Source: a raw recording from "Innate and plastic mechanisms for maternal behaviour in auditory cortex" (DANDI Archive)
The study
Virgin female mice can learn to retrieve isolated, calling pups while co-housed with a mother and litter. The authors imaged calcium in excitatory or inhibitory auditory cortex neurons of female mice during tones, pup calls and calls morphed in tempo, to ask how much of the cortex's sensitivity to calls is innate and how experience and oxytocin shape it.

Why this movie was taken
It is one of many recordings made to compare responses to sounds across mothers, naive virgins and co-housed virgins; it was not picked for what it shows. It is a two-photon view of excitatory neurons in the left auditory cortex of a living lactating mother (M001, C57BL/6). Cells brighten as calcium rises with firing; the indicator is not named. Trains of 32 kHz tones at several repetition rates were played, but sound times are not stored, so no change can be tied to a particular sound. One grey panel; 232 frames about 0.26 s apart, 0 to 59.14 s, an excerpt from a 1,610-frame recording. Frames are a running mean of 3 (0.8 s), lightly smoothed, at fixed contrast, without motion or bleaching correction. Scale is not recorded; the view may be rotated or mirrored.

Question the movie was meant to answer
Do excitatory neurons in a mother's auditory cortex respond to repeated tones, and does any response depend on repetition rate?

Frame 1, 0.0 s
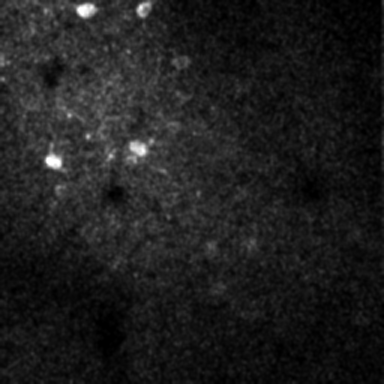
Excitatory neurons in a lactating mother's auditory cortex sit here within a mesh of dendrites and axons. Sound reaches such neurons through the thalamus and neighbouring cortical cells; when their summed input triggers spikes, voltage-gated channels admit calcium, and the indicator brightens. Local inhibition and synaptic depression normally limit how well cortical cells follow rapid repeats, so playing 32 kHz tones at several rates asks which tempos these neurons can still respond to, a property that matters for rhythmic pup calls.

At the start, most of the population is at low fluorescence. A few cell bodies show as faint rings, with indicator in the cytoplasm around a darker nucleus, as expected of healthy, quiet neurons. Four somata are far brighter, and one sends out a short process, probably a proximal dendrite. They could be firing, but two look filled throughout, so heavy expression with indicator in the nucleus, or chronically high calcium, is at least as likely; one frame cannot separate these. Small bright points and thin segments between cells are probably dendrites and axonal swellings crossing the focal plane. The dark gaps are probably blood vessels, which carry no indicator. Dimmer tissue away from the bright cells may reflect weaker labelling or illumination, not silence.

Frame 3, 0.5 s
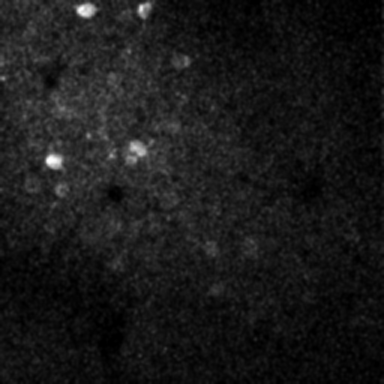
The circuit is probably losing calcium after a shared burst of activity that began before this excerpt. The mesh of dendrites and axons, which carries the pooled signal of many cells' processes, dims by nearly a fifth in half a second. Both large neurons and both edge neurons dim with it, and the thin neurites and a bright swelling above the brightest cell almost vanish. Thin processes have more membrane per volume than somata and usually clear calcium sooner, so they should be the first to go.

The dim neuron below the brightest cell does the opposite. It brightens a little into a complete ring around a dark nucleus, with another faint ring beside it, as if their somatic calcium were still rising. The small soma against the paired neuron stands out mainly because the larger cell has dimmed. A shift in imaging depth could also exchange structures, but the vessel gaps keep their outlines and the dim cells farther away stay put. The cause is unknown: sound-driven input, spontaneous activity and movement-related arousal are all possible.

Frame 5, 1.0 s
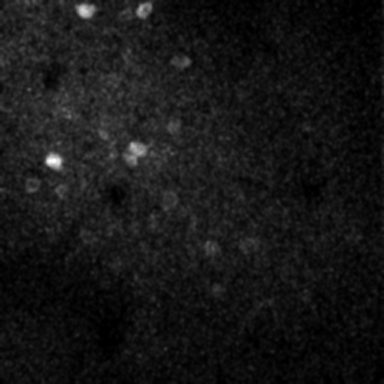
The shared calcium signal keeps decaying, and somata follow their own time courses within it. The mesh of processes has now lost about four fifths of its excess over the level it is approaching. The bright neurite points beside the paired neurons fade with it, as expected if they were active axons or dendrites clearing calcium. The faint cell beside the ring-shaped neuron peaks near 0.8 s, after the mesh began to fall, while that neighbour is already fading. Somata that received the same input may have spiked slightly later or longer, or their larger volume may slow the rise and fall of calcium.

The fading mesh also leaves other dim rings better contrasted against their surroundings, so their appearance need not mean that they fired. One of the two bright edge neurons now shows a dark nucleus inside its rim: its indicator is largely kept out of the nucleus, as in a healthy cell. The brightest neuron still looks filled, so indicator in its nucleus or high calcium remains possible. Slight tissue movement may be present, but the vessels and distant cells give no sign of a new depth.

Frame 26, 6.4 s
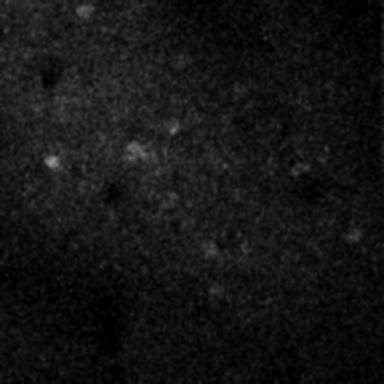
Most of the circuit returns to rest, while the pair's larger neuron probably fires once on its own. The mesh of processes settles by about 2 s. The ring-shaped edge neuron, its companion, the ring below the brightest cell and the brightest cell itself then dim smoothly over several seconds, as calcium is extruded and released from the indicator. Between 1.5 and 2.3 s the larger neuron brightens by almost half, then decays by about 4 s while the mesh and the other bright cells continue to fall. A change confined to one cell fits a few spikes better than movement of the whole tissue.

Two dim somata, one beside the far vessel gap and one near the far field edge, brighten between about 4 and 6.4 s. Their own activity or a slight local tilt could explain this. Most dim neurons and the vessel gaps stay as they were, so a lasting move to another depth is unlikely, and a smaller, dimmer spot is also what the brightest soma would look like as its calcium falls.

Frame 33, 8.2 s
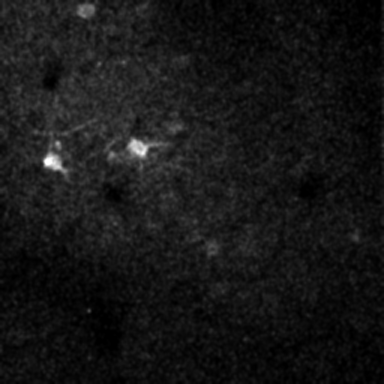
The two large neurons fire together, and calcium fills their somata and dendrites. After lying near their lowest level at 7.2 to 7.7 s, both more than double in brightness by 8.2 s. The brightest cell regains its upward process and the thin neurites above it, and its partner gains a side branch. One of the edge neurons brightens at the same moment, although more weakly. Back-propagating spikes, which invade the dendritic tree after firing near the soma, would light up cell body and branches together like this.

The mesh around them rises only slightly, and the vessel gaps and most dim neurons do not change, so best focus returning to these two cells alone is a poor explanation. Shared synaptic drive could make both fire, either from a common input or through local connections. The somata near the far vessel gap and field edge fade, by falling activity or slight tilt. The larger pair neuron shows a darker centre by 7.9 s, suggesting its nucleus mostly excludes the indicator.

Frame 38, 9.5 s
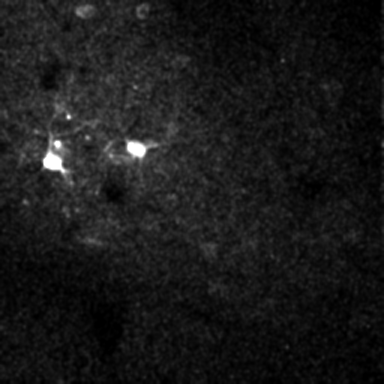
A second shared event begins across the labelled circuit while the two large neurons are still strongly active. Their somata brighten until they reach the display limit, and the brightest cell regains a thick upward dendrite, so calcium is high throughout both. They rose first, from about 7.9 s. Only from about 9.2 s does the surrounding mesh of dendrites and axons climb, reaching roughly a quarter above rest by 9.5 s, with bright points appearing over the brightest cell and near the paired neuron. The ring-shaped edge neuron starts to return with the mesh.

The last shared event was already fading at the start of the excerpt, about ten seconds earlier. In mouse visual cortex, neuropil follows a sensory stimulus more reliably than neighbouring somata do (PMC5519560), so this broad rise could be input from a sound, although spontaneous population activity is also possible. The large neurons' earlier start suggests separate drive. The darker centre of one soma disappears, but display saturation could hide it, so indicator entry into the nucleus cannot be inferred.

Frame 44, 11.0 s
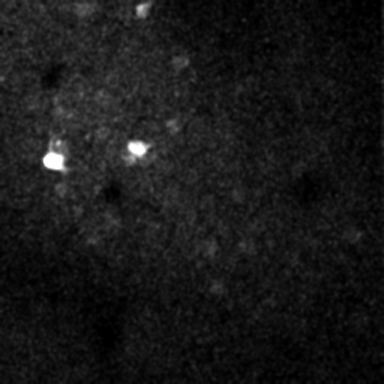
The shared event peaks and passes from fine processes to cell bodies. The mesh of dendrites and axons is brightest at about 9.7 s, the neurite points and oblique branch around the brightest neuron at about 10 s, and most of these have faded by 10.8 s. Somata lag behind: the ring-shaped edge neuron climbs steadily through 11.0 s, a dim ring beyond the pair brightens by about 10 s, and the neuron below the brightest cell starts to rise. Synaptic input and axonal firing would raise calcium in thin processes first, while a larger soma, perhaps firing several spikes, fills and empties more slowly.

The two large neurons stay at the display limit, so calcium changes within them are hidden. Their fine branches go first, as faster dendritic clearance predicts. The edge neuron's companion dims slightly as the edge neuron brightens, which shows that neighbouring cells can follow different inputs. The vessel gaps and non-responding dim cells hold their form, so an out-and-back movement is not needed to explain the sequence.

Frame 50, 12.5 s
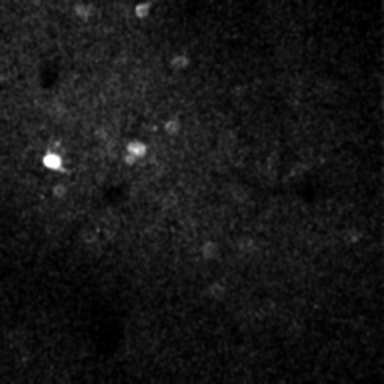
The neurons recruited by the shared event reach their peaks and begin to clear calcium. The ring-shaped edge neuron is brightest near 11.5 s, at about four times its resting level, and keeps a dark nucleus throughout. The neuron below the brightest cell peaks near 12.0 s as a ring. Both start falling by 12.5 s. A weak glow lingers in the mesh until about 12 s, so some synaptic or axonal activity probably outlasts the first peak.

The pair's larger neuron dims steadily from about 11.3 s and loses its side process, which makes the small soma beside it distinct. Calcium extrusion and buffering after the burst that began near 8 s would account for that, and the uneven interior emerges as the signal drops below the display limit. The brightest cell dims less and more slowly, so it may have fired longer or still be firing. The vessel gaps and other dim cells do not change with these signals, so loss of focus is unlikely to be the cause.

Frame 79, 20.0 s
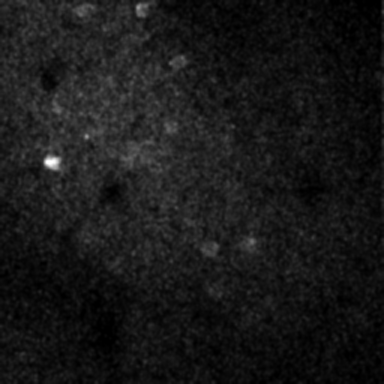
The circuit clears the shared calcium signal, the two large neurons fire again between events, and a new shared event is starting by 20.0 s. The edge neuron falls to half its peak in about 1.5 s and is near rest by 15 s. The ring below the brightest cell fades as well. At 15.4 to 15.9 s the brightest neuron rises by about a quarter and regains its two processes, while its larger partner brightens briefly too. The mesh hardly changes, so this looks like firing in these two cells, perhaps through an input they share. The brightest neuron then declines over several seconds; its partner reaches a haze by about 18 s.

From 19.7 s the mesh climbs again. By 20.0 s the edge neuron has more than doubled in half a second, a bright neurite point stands out between the large cells, and a soma farther away brightens. This onset comes about ten and a half seconds after the previous one. The brightest neuron does not join it, and continues to dim. A steady interval suggests an external schedule, such as the tone trains, but two or three events could still be coincidence.

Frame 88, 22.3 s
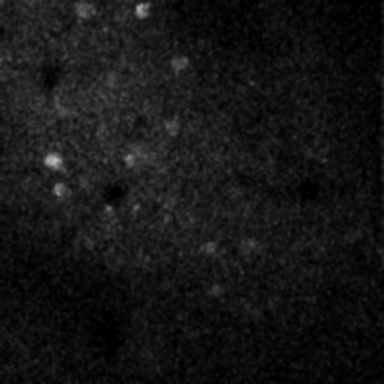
The shared event spreads through neurites and somata, then decays. The mesh peaks near 20.5 s at about a quarter above rest, stays high until about 21.3 s and is half gone by 22.0 s. The somata follow about a second later: the edge neuron, the ring below the brightest cell and the small partner peak near 21.2 s. The ring more than doubles and shows a dark nucleus, so its calcium signal comes from the cytoplasm. A dim ring beyond the pair also brightens, by about two thirds. The isolated neurite point fades by 22.0 s as two others appear beyond the vessel gap, which suggests that different axons or dendrites are active at different moments.

The same cells responded to the earlier event, as expected of a reproducible synaptic input. The brightest neuron ignores it, dimming until about 22.0 s while calcium is cleared from its earlier firing, and its larger partner barely changes. Strong baseline brightness is therefore no guide to which neurons this input recruits. The vessel gaps and unresponsive cells remain steady, so a return to another depth does not explain the selective rise.

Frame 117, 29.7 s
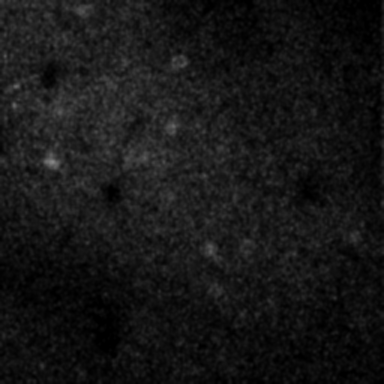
The shared response ends and the circuit rests, with isolated firing in a few cells. The edge neuron loses half its signal in about 1.8 s and is near baseline by 26 to 28 s. The ring below the brightest cell, the small partner and the neurite points fade sooner. They form no second peak, so calcium is probably being cleared without further shared input.

The brightest neuron and the edge neuron's companion each brighten modestly near 22.7 s. The companion then rises alone near 25.2 s, by more than half, and decays over about a second and a half. That is a clear candidate for spiking, because the edge neuron beside it continues to fall. The brightest neuron fades through 29.7 s to about its lowest level so far, as expected after activity. Bleaching cannot be the main cause, because the resting mesh keeps nearly the same brightness it had between earlier events. Small bright points, probably neurites, appear beside the upper vessel gap by 24.8 s. One dim neuron beyond the pair shows a ring around a dark nucleus, so its indicator stays cytoplasmic, as in a healthy cell.

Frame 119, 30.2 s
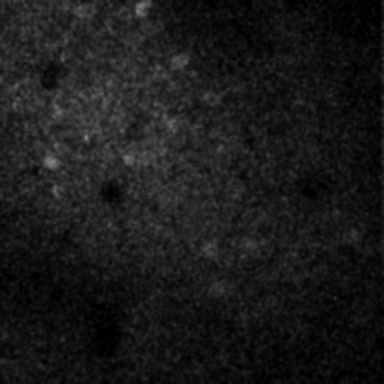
A new shared event begins, again after about ten seconds. The mesh of dendrites and axons brightens by about a third within half a second, reaching half its rise near 29.9 s. The isolated neurite point and the pair's small partner rise with it, the edge neuron almost triples by 30.2 s, and the ring below the brightest cell appears as a partial outline. The order from mesh to soma repeats that of the earlier events and fits synaptic input reaching the local circuit, followed by spikes in the cells it drives hard enough.

The brightest neuron does not brighten, and its larger partner changes only slightly, so the input is selective among nearby cells. A slice richer in labelled processes would also look brighter, but the vessel gaps and dim unresponsive neurons do not shift. The repeated interval now makes chance timing less likely and a scheduled stimulus more likely. Without the sound record, a tone train cannot be separated from rhythmic spontaneous activity or from a movement that a sound provokes.

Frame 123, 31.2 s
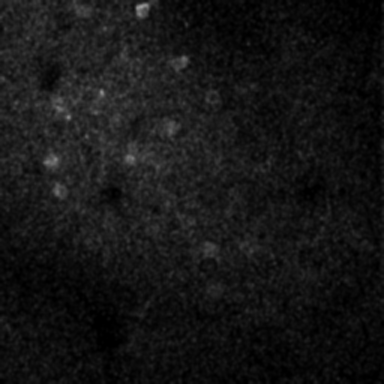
The shared event peaks and is already ending. The mesh is brightest near 30.5 s, about a third above rest, and falls past half by about 31.0 s, so it stays high for only about one second, half as long as the event near 20 s. A shorter train, a different repetition rate or weaker recurrent activity could each do that. The edge neuron peaks with the mesh, nearly four times brighter than at rest, then starts to decline. The ring below the brightest cell and the pair's small partner peak a little later, near 30.7 s, and keep a strong signal at 31.2 s, as somata that clear calcium more slowly would.

The isolated neurite point fades after 30.5 s while another stays bright nearer the upper vessel and a third appears by 31.2 s, so several processes with different timing contribute. A small neuron beyond the pair resolves as the mesh around it darkens. The brightest neuron stays dim and did not take part. The ring's nucleus grows less distinct, but at this signal level noise or a small movement could blur it.

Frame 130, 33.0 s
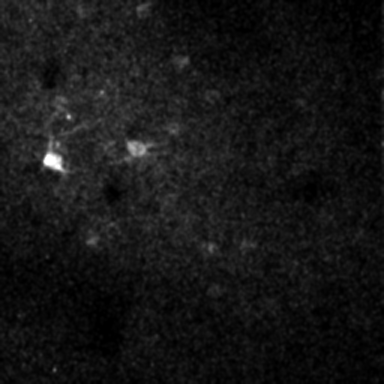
The two large neurons fire together, this time between shared events. While the edge neuron, the ring below the brightest cell and the small partner continue to clear calcium, the brightest soma brightens steeply from 32.5 s. It triples by about 33 s and regains its upward process; an oblique neurite above it also lights up. The larger partner follows within about a quarter of a second, emerging from haze with its own processes. Back-propagating spikes that admit calcium into dendrites and soma would give this pattern.

The mesh of other processes rises only slightly, so the circuit as a whole is not recruited. The neurons that just responded to the shared event do not rise again, and the large pair did not respond to it. These are therefore two differently driven groups of cells. The pair's near-coincident onset suggests a common input, or a connection between them. A swelling near the brightest cell had already brightened about a second earlier, so it may belong to another neuron. The partner's rim around a darker, mottled centre suggests its nucleus largely excludes indicator. The brightest neuron's full recovery also argues against bleaching as the cause of its long dimming.

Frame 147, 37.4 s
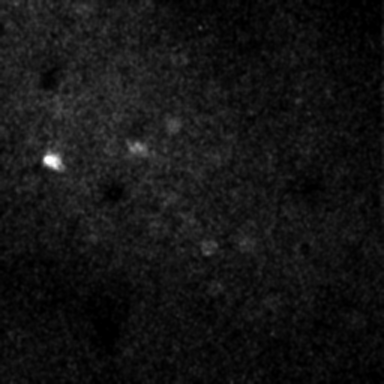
The large neurons clear calcium after their joint burst, fine branches first and cell bodies last. The brightest soma peaks near 33.5 s; its branches and the oblique neurite have largely gone by about 34.6 s, and its upward process is lost by 36.6 s. Thin dendrites, with more membrane per volume, usually clear calcium faster than somata. The pair's larger neuron changes from a mottled ring to a brighter body by 33.8 s, then loses about half its extra signal in two and a half seconds and ends as a fragment.

The brightest neuron declines more slowly and levels off from about 36.4 s, still well above rest. It may keep firing at a low rate after its partner stops, so the two cells share an onset but not an end. The ring below the brightest cell and the small partner stay quiet, as they did in other gaps between shared events. The dim somata beyond the vessel gaps vary a little, but the tissue structure does not change with the large cells' decay, so movement is a weaker explanation than calcium clearance.

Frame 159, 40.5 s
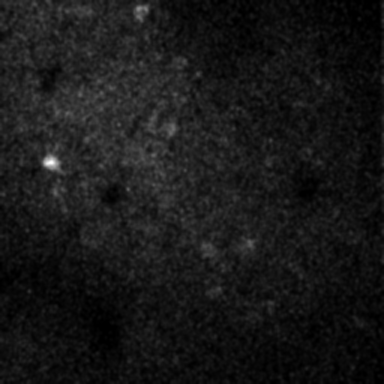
The brightest neuron loses its remaining calcium as another shared event starts. Its soma holds near the same level until about 38.4 s, then falls by roughly a fifth by 39.9 s and further by 40.5 s, with a thin process still attached. A brief change in its shape near 38.9 s coincides with a small sideways movement of the tissue, so it should not be read as firing. The pair's larger neuron thins to haze.

Between 39.9 and 40.5 s the mesh around the upper vessel climbs steeply, the edge neuron reappears, and the neuron below the brightest cell begins to return as a partial outline. A soma beyond the lower vessel gap gains a brighter spot. The same cells rose in the previous shared event about ten and a half seconds earlier, while the large pair again stays out. Near-constant spacing over several events favours an external trigger such as the tone trains, though a sound-provoked movement or an internal rhythm could also recur. Refocusing would have to select the same responding cells each time without disturbing the vessels or quiet cells.

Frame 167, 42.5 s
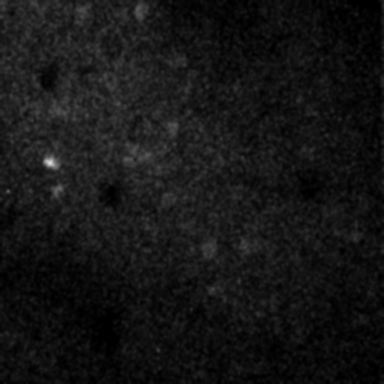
The shared event peaks and decays, with somata again outlasting the fine processes. The mesh is brightest near 40.7 s, about a quarter above rest, and half gone by 41.7 s. The edge neuron peaks with it at about four times its resting level. The neuron below the brightest cell opens into a small ring by 41.2 to 41.5 s, more than twice its resting brightness, and then dims into an uneven patch by 42.5 s as calcium is cleared. Its nuclear outline is hard to follow once the rim is faint.

The small partner responds weakly this time, and the dim ring beyond the pair rises less than it did at 20 and 30 s. Response strength therefore varies among cells from event to event, through adaptation, background state or a different stimulus; a slightly different focus cannot be excluded. The brightest neuron continues its own decline and becomes narrower. It is clearing calcium from earlier firing and shows no response here. The edge neuron fades after 41.7 s while its companion stays near rest.

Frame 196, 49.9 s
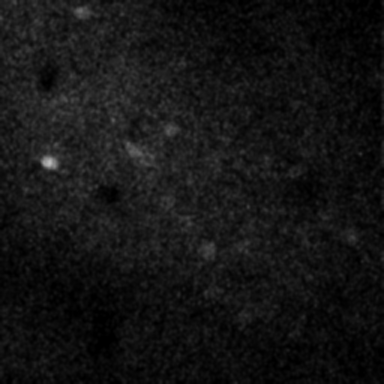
Small groups of neurons fire in changing combinations while the wider circuit is quiet. Near 44.2 to 44.5 s the edge neuron's companion brightens about threefold and the pair's larger neuron nearly doubles, almost together. The brightest cell does not join them: its signal keeps falling to its lowest level near 46.6 s. Then, from about 46.8 s, the brightest cell more than doubles, with a long upward dendrite and a process on its opposite side by 47.4 s, and the larger neuron brightens with it. Both decline again, dendrites before somata.

Calcium entry during spikes, carried into the dendrites by back-propagation and cleared there first, would follow this order. The larger neuron thus takes part in two separate events with different companions, as a cell drawing on several inputs could. The mesh stays at rest throughout, the ring-shaped edge neuron is silent, and the neuron below the brightest cell fades away by about 45 s. Most dim somata and vessel gaps also hold steady, so this activity is probably spontaneous or internally driven, outside the shared ten-second events.

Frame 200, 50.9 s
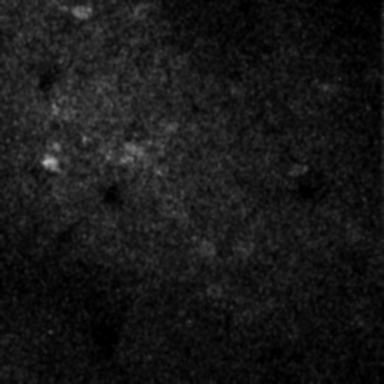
Another shared event begins about ten and a half seconds after the last. The mesh of dendrites and axons reaches half its rise near 50.9 s, and fine processes light up around the large neurons: a small spot just above the brightest soma by 50.7 s, then points between it and the pair and below the upper vessel by 50.9 s. The brightest soma itself does not brighten. Back-propagating spikes would raise calcium there too, so the spot is more likely another cell's neurite, or a dendrite of this cell receiving local synaptic input.

The pair turns into a patchy cluster, mostly because the small partner brightens, as it did in most earlier shared events. The edge neuron's companion rises modestly, and the ring-shaped edge neuron is starting to return. A dim soma appears beside the far vessel gap, and a slight movement may contribute there, but the gaps and most dim cells hold their form. The recurring onset, at the expected time and in much of the same circuit, supports timed input more than a random shift of the tissue.

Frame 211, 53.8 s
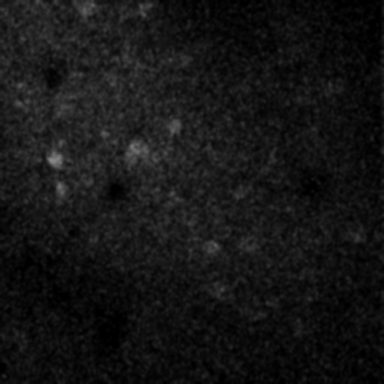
The shared event spreads to somata and lasts longer than the one before. The mesh peaks near 51.5 s, about a quarter above rest, and is not half gone until about 53.0 s. The neuron below the brightest cell appears by 51.5 s as an open ring around a dark nucleus and stays bright to about 53 s, after which its outline becomes a compact patch. The neurite point between the large neurons and the small partner peak early, near 51.5 to 51.7 s, and fade sooner.

The ring-shaped edge neuron responds, peaking near 52.5 s, but at little more than half its strength at 40.7 s, and the dim ring beyond the pair barely changes. Synaptic depression, a less effective stimulus or a change in brain state could weaken a response like this; the modest sideways movement near 53.8 s comes too late to explain it. Event length and strength thus vary separately: this event is long in the mesh yet weak in one of its most regular responders. The brightest neuron again dims without responding, so the event does not recruit all active cells.

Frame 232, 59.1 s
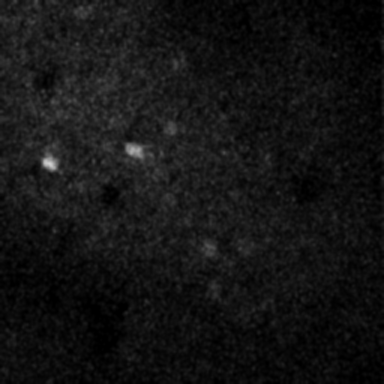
The two large neurons fire separately here, each admitting calcium into its soma and proximal dendrites, while the wider circuit rests. The brightest neuron starts to recover by 55.3 s and flares by 56.3 s to nearly three times its recent low, with an upward dendrite and a process on its opposite side. The pair's larger neuron stays a haze. That partner then brightens by 58.4 s, more than doubling, with its own processes, as the first neuron is already declining; both are dimmer by 59.1 s. A single depth shift would not produce this two-second stagger, especially as the vessel gaps, the compact soma beside the pair and the dim somata beyond the lower vessel gap mostly persist. The quick rise and slower decline, with dendrites lost first, suit calcium entry and clearance.

The mesh stays near rest and the ring-shaped edge neuron is quiet, so neither flare belongs to a shared event. The cell below the brightest neuron fades by 57.3 s as its calcium clears. The staggered firing shows that the large pair's shared bursts at other times do not reflect fixed coupling. Without sound times, these flares cannot be assigned to a tone or a repetition rate.

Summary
Excitatory neurons in auditory cortex sum thalamic and local input. When they spike, voltage-gated channels admit calcium and the indicator brightens, then calcium is cleared. Two kinds of activity run through this movie. First, a shared event recurs about every 10.4 s: one is fading at 0 s, and others begin near 9.5, 20, 30, 40.4 and 50.9 s. Each time the mesh of dendrites and axons rises by about a quarter to a third above rest for one to two seconds. A ring-shaped neuron at the field's edge, a dim neuron below the brightest cell, neurite points and a few other somata brighten with it, somata often peaking later and decaying over a second or two. Second, two large neurons and an edge neuron fire on their own schedule. The large pair bursts with dendrites near 8 s and 33 s, again more weakly near 16 and 47 s, and separately near 56.3 and 58.4 s. Vessel gaps, quiet dim cells and the resting mesh stay nearly constant, so depth movement and bleaching are not the main causes. Small sideways movements occur, and slight depth changes cannot be excluded.

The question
The movie probably contains responses to the repeated tones, but cannot prove it. Shared events at intervals of 10.0 to 10.5 s, in much of the same circuit, are what regularly scheduled tone trains would produce. The large pair's bursts show no such timing and are probably spontaneous or driven by something else. Because sound times are missing, an internal rhythm or a sound-provoked movement could also recur this way; a tone response is the more likely reading, not a measured one. Rate preference cannot be read. The events differ in length, about 1 s near 30 s and about 2 s near 20 and 51 s, and the edge neuron's last response is the weakest, but which train was played each time is unknown and adaptation could change the size. Sound times and several repeats of each rate would settle both points.

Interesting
First, the responding group and the brightest neurons are largely different cells. The edge neuron rises three- to fivefold in most shared events, whereas the brightest neuron usually keeps fading through them. The brightest cells are therefore a poor guide to which neurons follow the recurring input. I am fairly confident of the difference, less so of its cause. Recording the same cells during silence, tones and calls would test it.

Second, the mesh rises first and often outpaces the somata. In mouse visual cortex, neuropil responds to stimuli more reliably than neighbouring cell bodies (PMC5519560), so here it may report input that only some neurons turn into spikes. Light from the mesh can also leak into faint cells, so small rises in dim somata are uncertain. Labelling only cell bodies, or only incoming axons, would separate the two.

Third, the large neurons change partners: they fire together near 8 and 33 s, the larger pair neuron fires with an edge neuron near 44.5 s, and the pair is two seconds apart at the end. They may share some input without being tightly coupled. Arousal or movement could set their timing; video of body and pupil alongside longer recordings would help.

